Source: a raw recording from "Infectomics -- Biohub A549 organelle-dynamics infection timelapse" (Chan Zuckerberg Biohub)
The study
Live A549 human lung adenocarcinoma cells carrying fluorescent reporters are filmed in 3D on Mantis, a correlative label-free and light-sheet fluorescence microscope, in three conditions: uninfected, Dengue virus at MOI 5 and Zika virus at MOI 5, with 81 fields each, one well per condition.

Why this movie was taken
It is one field of the Dengue well (B3), part of a collection for following cell and organelle dynamics during infection; it was not chosen for what it shows. Left panel: fluorescence, green = CAAX-mScarlet (plasma membrane), magenta = H2B-IFP (nucleus). Right panel: label-free phase of the same field, one plane. No channel reports which cells are infected. There are 11 frames, 120 min apart, from 5 h to 25 h after infection (taking the archive's 'hours post perturbation' as the first frame); 0.260 µm per pixel. Fluorescence is a projection that may not span the cells' whole depth, shown with gamma 0.7 and fixed contrast; the brightest parts can saturate. Bleaching, drift and focus are not corrected. Fields of one well can overlap, so they are not independent replicates.

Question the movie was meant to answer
What, if anything, changes in the shape, membrane, nuclei, position or number of cells in a Dengue-exposed well over this period?

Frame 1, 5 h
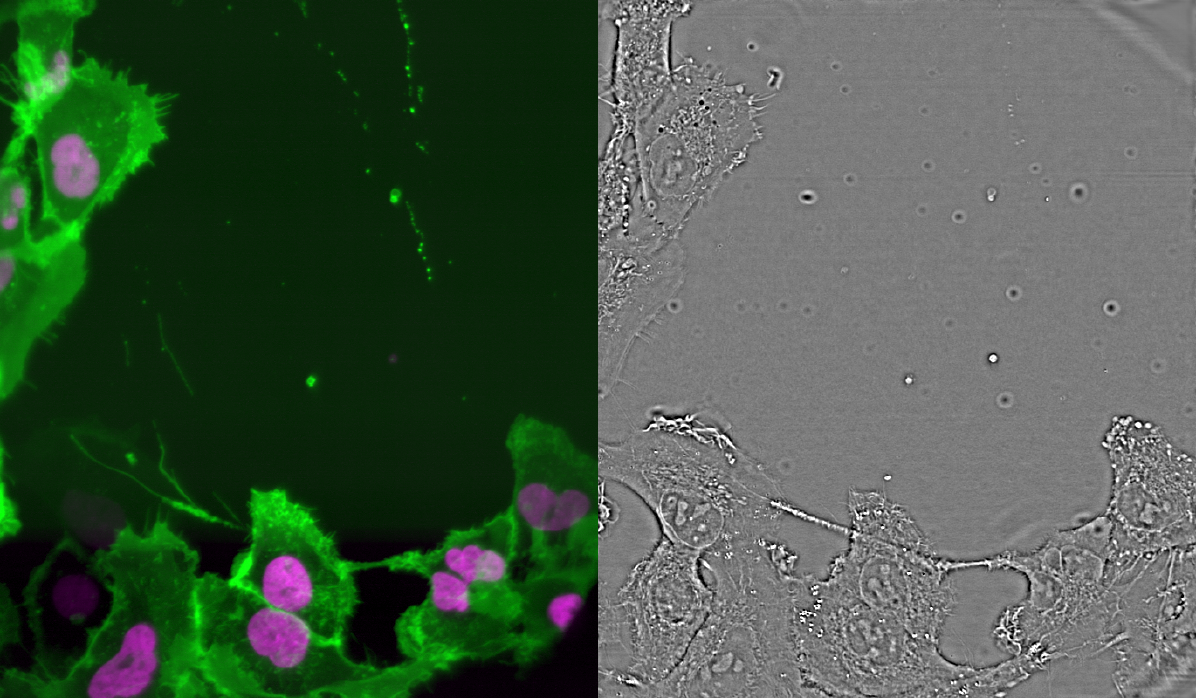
These are A549 cells, an epithelial line from a human lung adenocarcinoma that spreads on the substrate, forms loose contacts and crawls wherever there is free space. CAAX-mScarlet, held in the membrane by a lipid anchor, outlines the cell surface, and H2B-IFP marks chromatin. Dengue is a positive-strand RNA virus; in other work flaviviruses enter by endocytosis, replicate and assemble on remodelled ER membranes and leave through the secretory pathway (PMC8041242). The movie asks whether shape, nuclei, movement or cell number change meanwhile, but nothing here shows which cells are infected.

At 5 h the cells look viable and adherent: they lie flat in islands around a large open space, with clear nucleoli in phase. Most nuclei are smooth interphase ovals, but the cell across the small gap in the lower island has several chromatin lobes or nuclei, so nuclear shape already varies. Free margins carry short spikes and ruffles, and membrane marker is concentrated where neighbours touch. A thin strand links two cells across that gap. Beaded lines of membrane on the bare substrate are probably retraction fibres left by cells that moved earlier. One ruffling cell in the lower island is plain in phase but nearly lacks both reporters, so expression varies and a dim cell is not necessarily a sick one. No cell shows obvious damage, as expected this early, though one frame cannot exclude infection.

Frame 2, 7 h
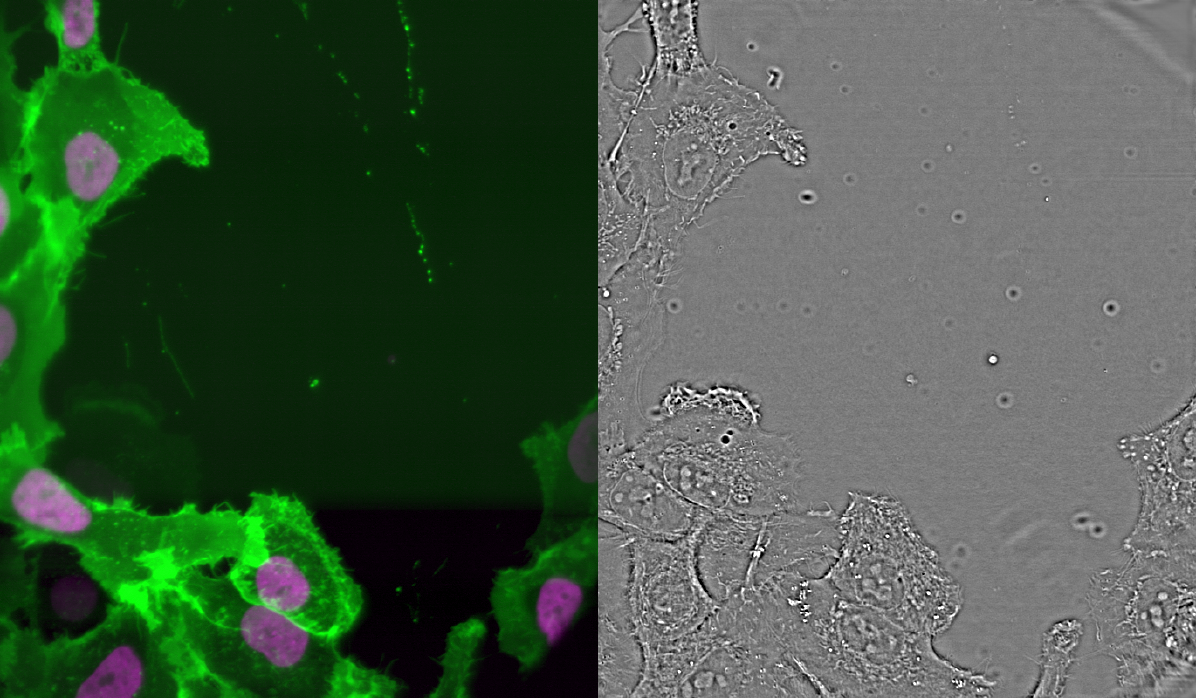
The cells are crawling and rearranging their contacts, with no sign of damage. In the lower island a cell has come in from the left and spread a broad sheet along its neighbours, and membrane marker is now dense where they meet, probably from overlapping or folded membranes. The long strand lying there at 5 h is gone; it may have been a process of this cell that widened into the sheet. The nearly unlabelled cell still ruffles at its free edge, and the upper cell has drawn its broad, spiky margin into one pointed protrusion over open substrate.

On the other side, the thin link has broken. The lobed-nucleus cell it joined has left its place, shedding membrane scraps, and probably crawled out of view; no rounded corpse remains. The older beaded trails have not moved, consistent with inert remnants. Uninfected A549 cells move like this too, so infection need not be involved.

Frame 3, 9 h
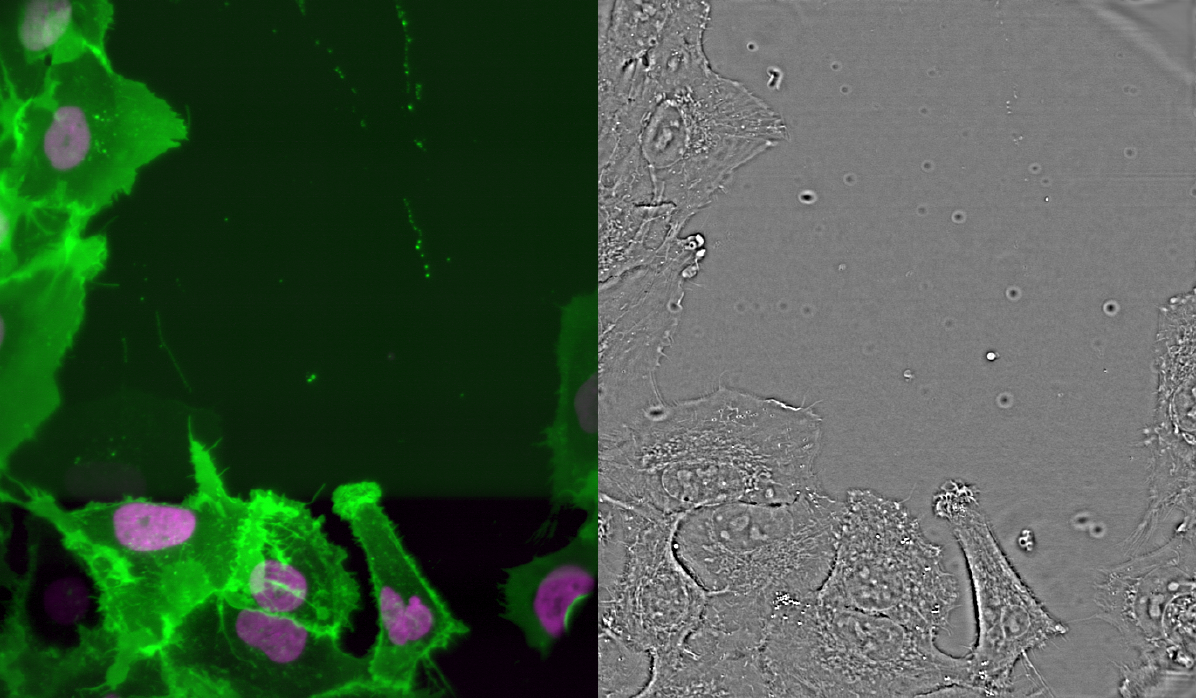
The crawling cells are now bringing their bodies along behind their leading edges. In the lower island, the nucleus of the cell that spread a sheet at 7 h has moved forward into that sheet, leaving a narrowed tail behind. This cell also sends a new spiky protrusion past the nearly unlabelled cell, while its sheet appears to overlap the next cell's nucleus, where membrane marker is added over the chromatin. The nearly unlabelled cell has flattened its thick ruffle into a broad, thin lamella, so it is actively spreading despite its weak reporters.

A slender cell with a lobed nucleus and a ruffled, club-shaped front has entered from below. It is probably the cell that left earlier, supporting migration rather than death; the process seen there at 7 h was probably its tip. Across the gap, another cell has lengthened along its neighbour. No cell divides or dies in view, and nothing here points specifically to infection.

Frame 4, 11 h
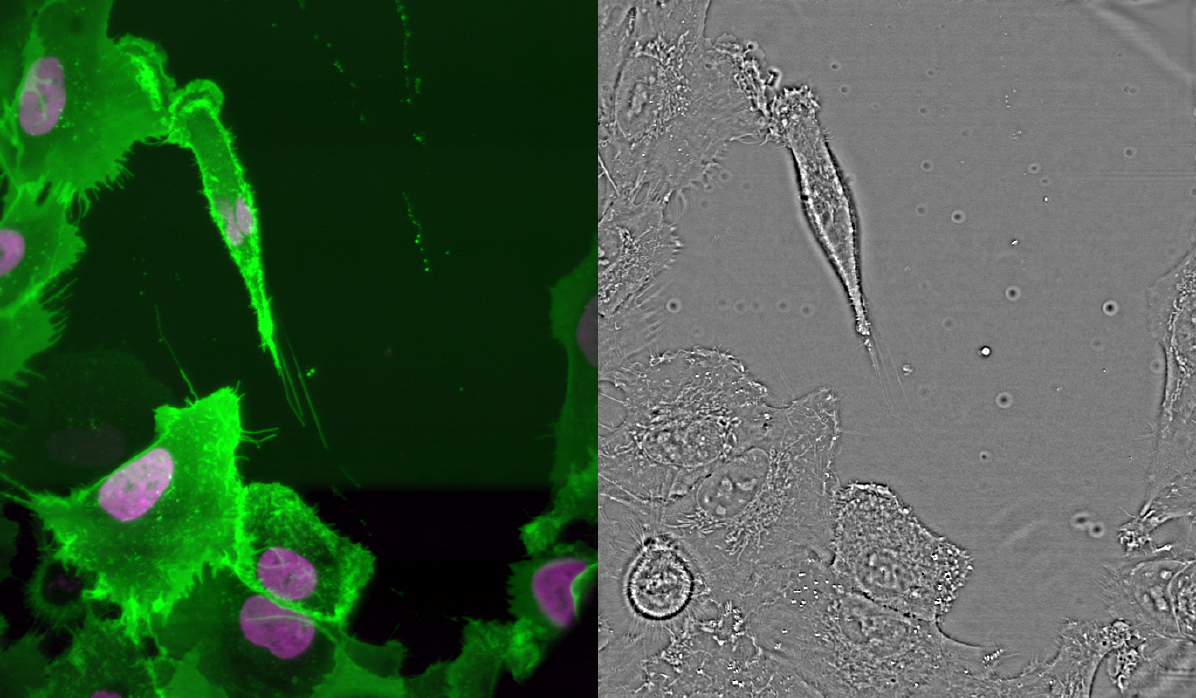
The slender cell has made a fast, directed run across the open space. Its ruffled front, paired nuclear lobes and tapering rear identify it as the cell seen near the lower island at 9 h. Its nucleus has travelled roughly 110 µm in 2 h, close to 1 µm per minute, and taut retraction fibres point back along its path, so its rear adhesions are probably peeling off as contraction pulls the body forward. The nucleus now looks narrower, as if squeezed by the stretched body. The front has met the upper cell's ruffled margin, so contact may now slow or turn it.

In the lower island, the spiky protrusion has widened into a broad lamella and the nucleus has followed. The left-hand cells show the opposite: part of their margin has withdrawn, leaving long fibres.

A weakly labelled cell at the lower left, flat at 9 h, has rounded up with fine fibres radiating from its edge. Its smooth nuclear disc has been replaced by condensed, clumped chromatin in an irregular bar, which favours mitosis, although the projection may miss part of the raised cell and one frame cannot exclude early death. None of this is specific to Dengue.

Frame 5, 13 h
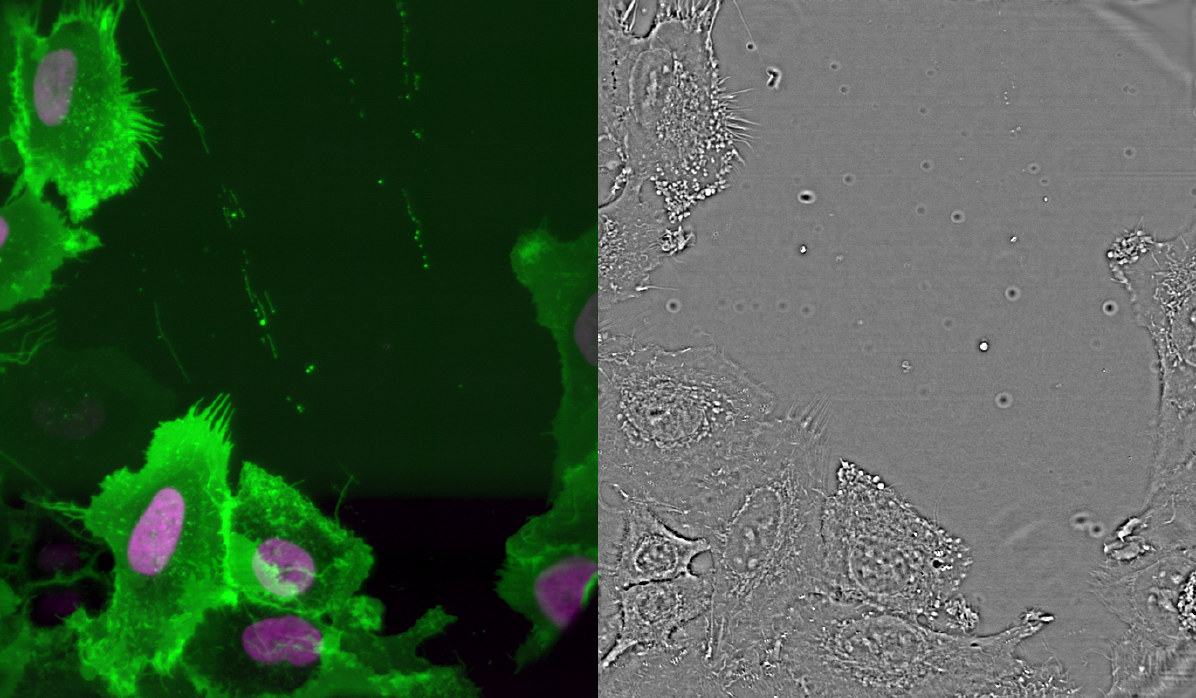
The rounded cell at the lower left was in mitosis, which settles the question left open at 11 h. Two small, angular cells now sit in its place, each with a nucleus in phase and faint chromatin signal, joined by thin processes to the substrate and neighbours. They are probably daughters respreading after division, so this cell could still divide, though its infection status is unknown.

The slender cell has gone, and contact with the upper cell evidently did not stop it. A broken line of fresh membrane fibres follows its path and continues past the upper cell to the field's edge, so it probably crawled out of view. Some fibres have already broken into beads, supporting the earlier reading of older trails as retraction fibres.

The upper cell has narrowed, leaving long spikes along its withdrawn side and a thick, ruffled tip. Across the gap, a cell now pushes a ruffled protrusion into open space. Nothing indicates viral damage.

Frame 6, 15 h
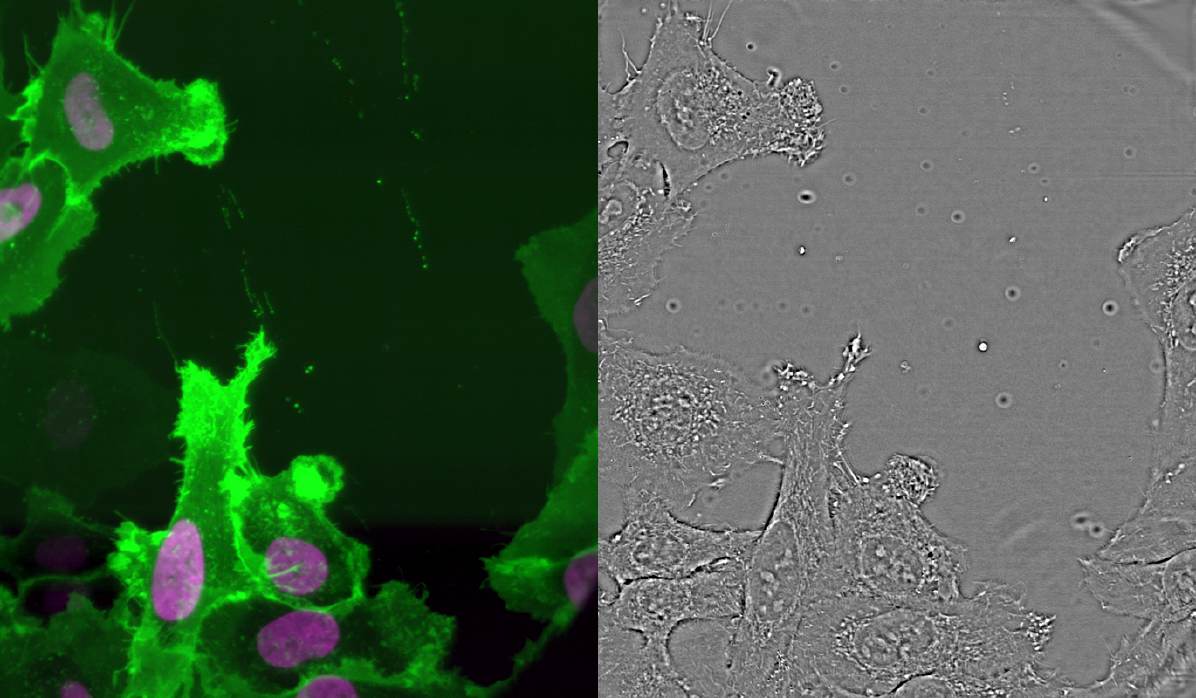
The cells are changing direction, and their fronts are advancing faster than their nuclei. In the lower island, the spiky lamella has grown into a long, forked front over open substrate, dense in membrane marker, while its nucleus has slipped back by about 10 µm and lengthened, so the cell is stretching rather than moving as a unit. Each branch reaches an old membrane fibre, one in the slender cell's trail and one in an older track, so deposited fibres may offer footholds, though the meetings could be chance.

The upper cell has repolarised: its former ruffled tip has withdrawn, and the side that carried long spikes now ends in a ruffled, club-shaped front facing open space. Fibres beside it have disappeared, perhaps covered or swept up. Its lower neighbour has spread a smooth lamella and brought most of its nucleus into view, while the adjacent island cell has raised a compact ruffle.

The probable daughter cells have flattened and lengthened, supporting post-mitotic respreading. Across the gap, the ruffled protrusion has thinned and partly withdrawn. Active spreading and intact nuclei still give no sign of viral damage.

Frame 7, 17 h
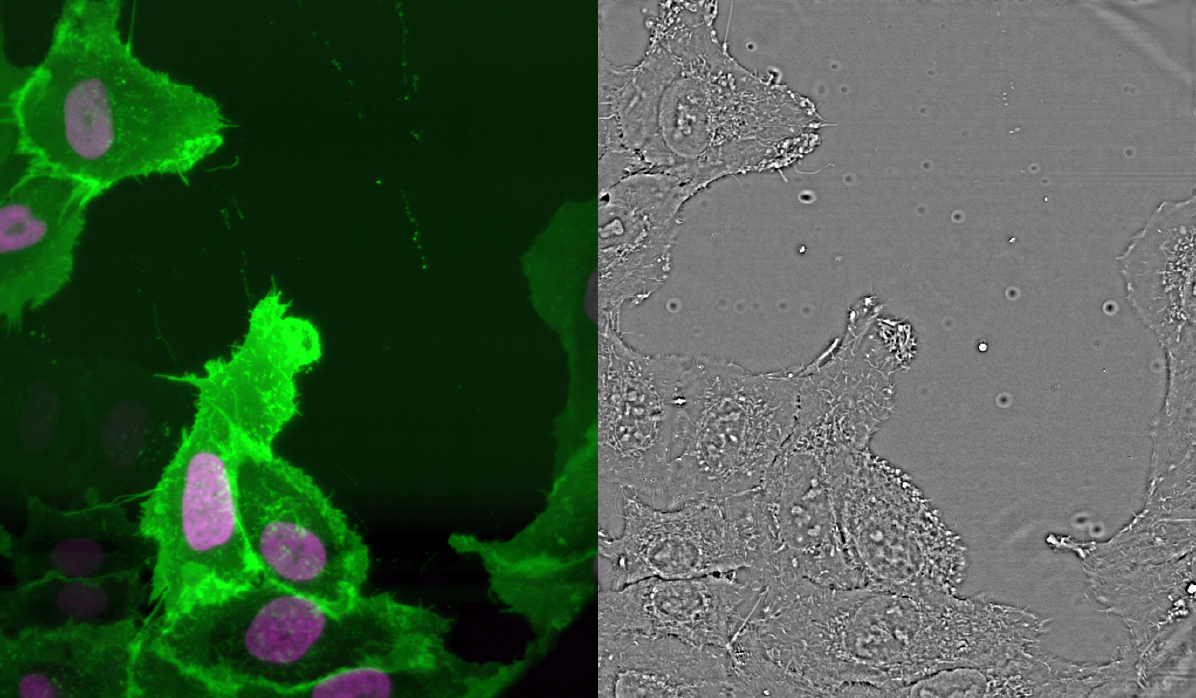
The lower-island cell has chosen one of its two leading branches and is now bringing its body forward. The branch on the slender cell's fibre trail has widened into a lobe with a thick, ring-like ruffle; the other has collapsed to thin processes, and the nucleus has advanced about 19 µm. Probably the competing fronts shared limited actin and membrane until one won, after which contraction pulled the nucleus up. Beside it, the neighbour's compact ruffle has flattened back into the cell margin.

Where the nearly unlabelled cell lay alone, two weakly labelled cells now share its territory, with a faint border between them and a small dense spot that could be a midbody. Division is possible, with rounding falling between frames. Against it, one nucleus carries only about two-thirds of the other's H2B signal, most of the membrane-marked vesicles lie in the cell with the stronger nucleus, and both cells are already flat with large nuclei, unlike the small daughters seen at 13 h. A second weak cell may instead have crawled in from the field's edge.

The earlier daughters have shifted toward space the advancing cell vacated. The upper cell's club has thinned to a tapered tip, and a cell across the gap extends a narrow process. Continued motility argues against widespread viral injury so far.

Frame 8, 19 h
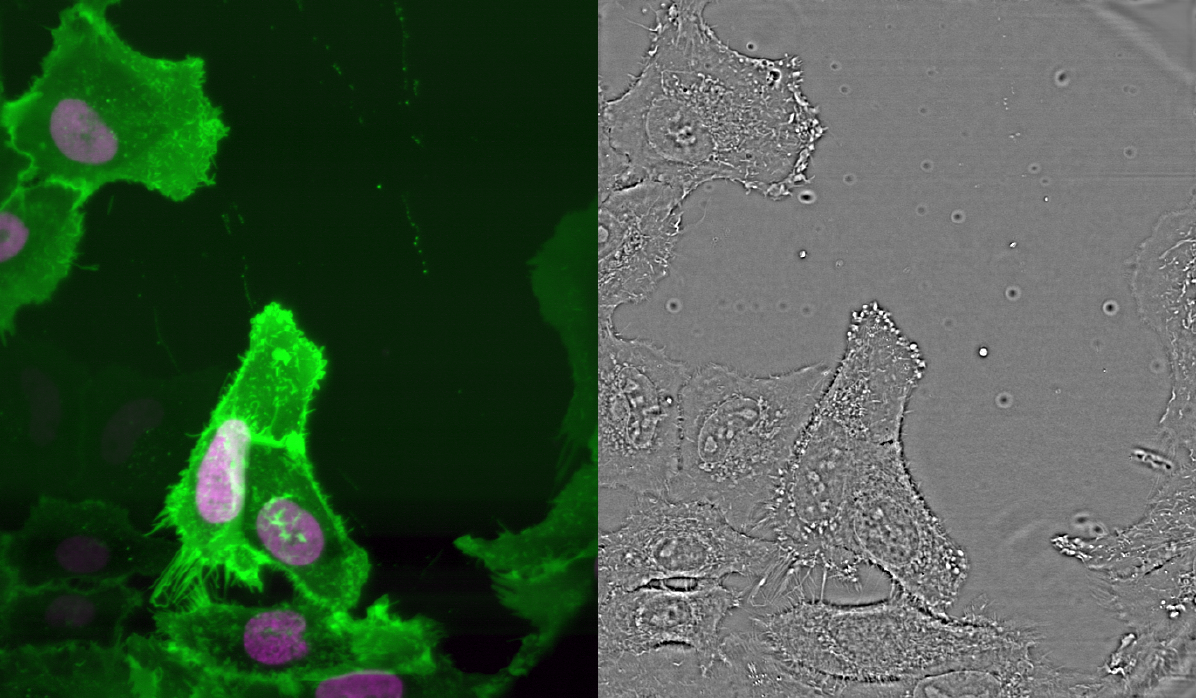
The lower-island cells are shortening and pulling apart at the rear. The leading cell's tip has drawn back slightly and its ring-like ruffle has flattened, while its nucleus has moved forward about 9 µm and narrowed at its front end. Its rear has withdrawn from the cell below, opening a gap crossed by a comb of retraction fibres. Probably actomyosin contraction is peeling off rear adhesions while the front pauses, so the winning branch at 17 h did not bring sustained advance. The lower cell has narrowed and its nucleus is newly indented and smaller in outline, possibly from mechanical strain.

The border between the two nearly unlabelled cells has become a continuous line of membrane marker, so they are separate cells. A smaller dense spot remains beside it, as a midbody remnant or debris might, but their nuclei still differ in H2B signal, so whether they are sisters stays open. The earlier daughters are also parting, with a slit between their bodies.

The upper cell has spread its tapered tip into a broad, ruffled front. No cell in view rounds up or dies; contraction and gap opening occur in uninfected A549 cells too, so Dengue cannot be inferred.

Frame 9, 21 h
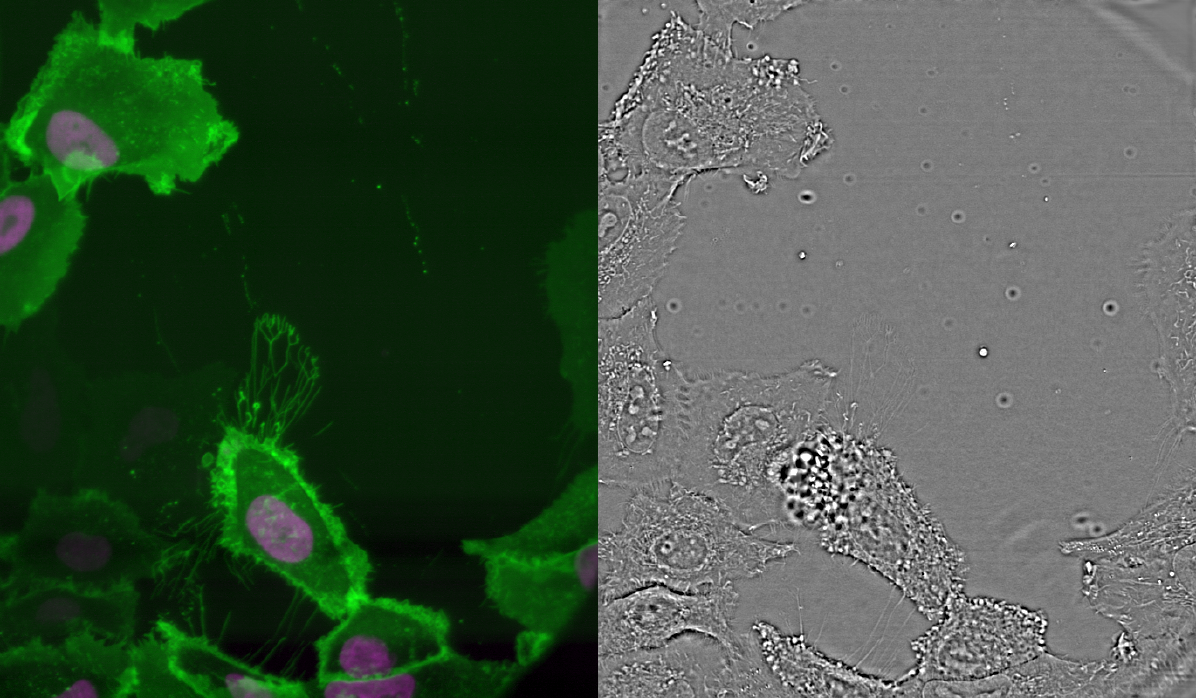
The leading lower-island cell has pulled in from every side and is probably dying. Its flat body and large nucleus are gone from the projection, leaving branched retraction fibres where its front and rear had adhered. A compact cluster of refractile, bleb-like bodies lies in phase over its former nuclear position, partly against its neighbour. Two small, faint, compact H2B spots at the cluster's edge may be condensed chromatin, though the projection may miss more above it. This fits collapse in place better than crawling away, and the rear withdrawal at 19 h may have been the start of it rather than a step in migration. Blebbing suggests apoptosis, but a rounded mitotic cell lifted above the imaged depth is not fully excluded.

Its neighbour keeps a smooth, intact nucleus and spreads with a ruffled margin. Below, the indented-nucleus cell has probably contracted and shifted about 23 µm sideways into a compact shape, since the compact cell's nucleus carries a similar notch; it leaves drawn-out fibres over bare substrate. The narrow cell now at the lower edge is then more likely a neighbour than a daughter.

One probable death cannot be attributed to Dengue; uninfected cells die too, and infection is unmarked.

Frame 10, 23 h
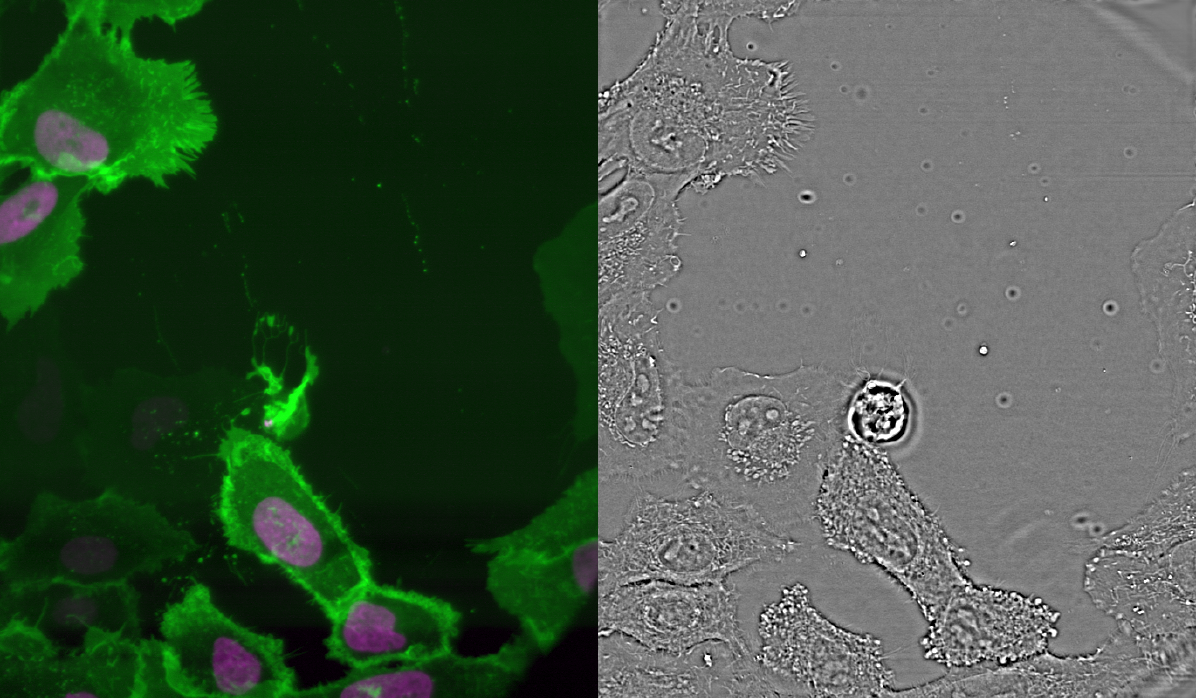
The collapsed cell has condensed into a small, round, highly refractile body, which makes death the likelier reading of the 21 h blebbing. The body has shifted about 24 µm and now sits just beyond its intact neighbour, on the fibres where its old front adhered. One compact, intense chromatin fleck about 2 µm across lies at its edge, consistent with pyknosis or fragmentation, though the projection may miss deeper chromatin. Thick membrane arms now run along some remaining fibres, probably tethering the body and perhaps drawing it along them; respreading after mitosis is less likely but not excluded.

Membrane-marked spots lie over the near cell of the weakly labelled pair, whose nucleus is ringed by granules in phase. Similar spots were present in this territory long before the collapse, so most are probably the cell's own endosomes or other internal membranes. Debris resting on it or taken up could add some, but uptake is not shown.

Other cells remain active. The narrow lower cell has broadened, with its nucleus now in view, as a neighbour moving in from below would do. The upper cell's ruffles have given way to a fan of radial spikes. One probable death among motile neighbours does not show Dengue-induced killing.

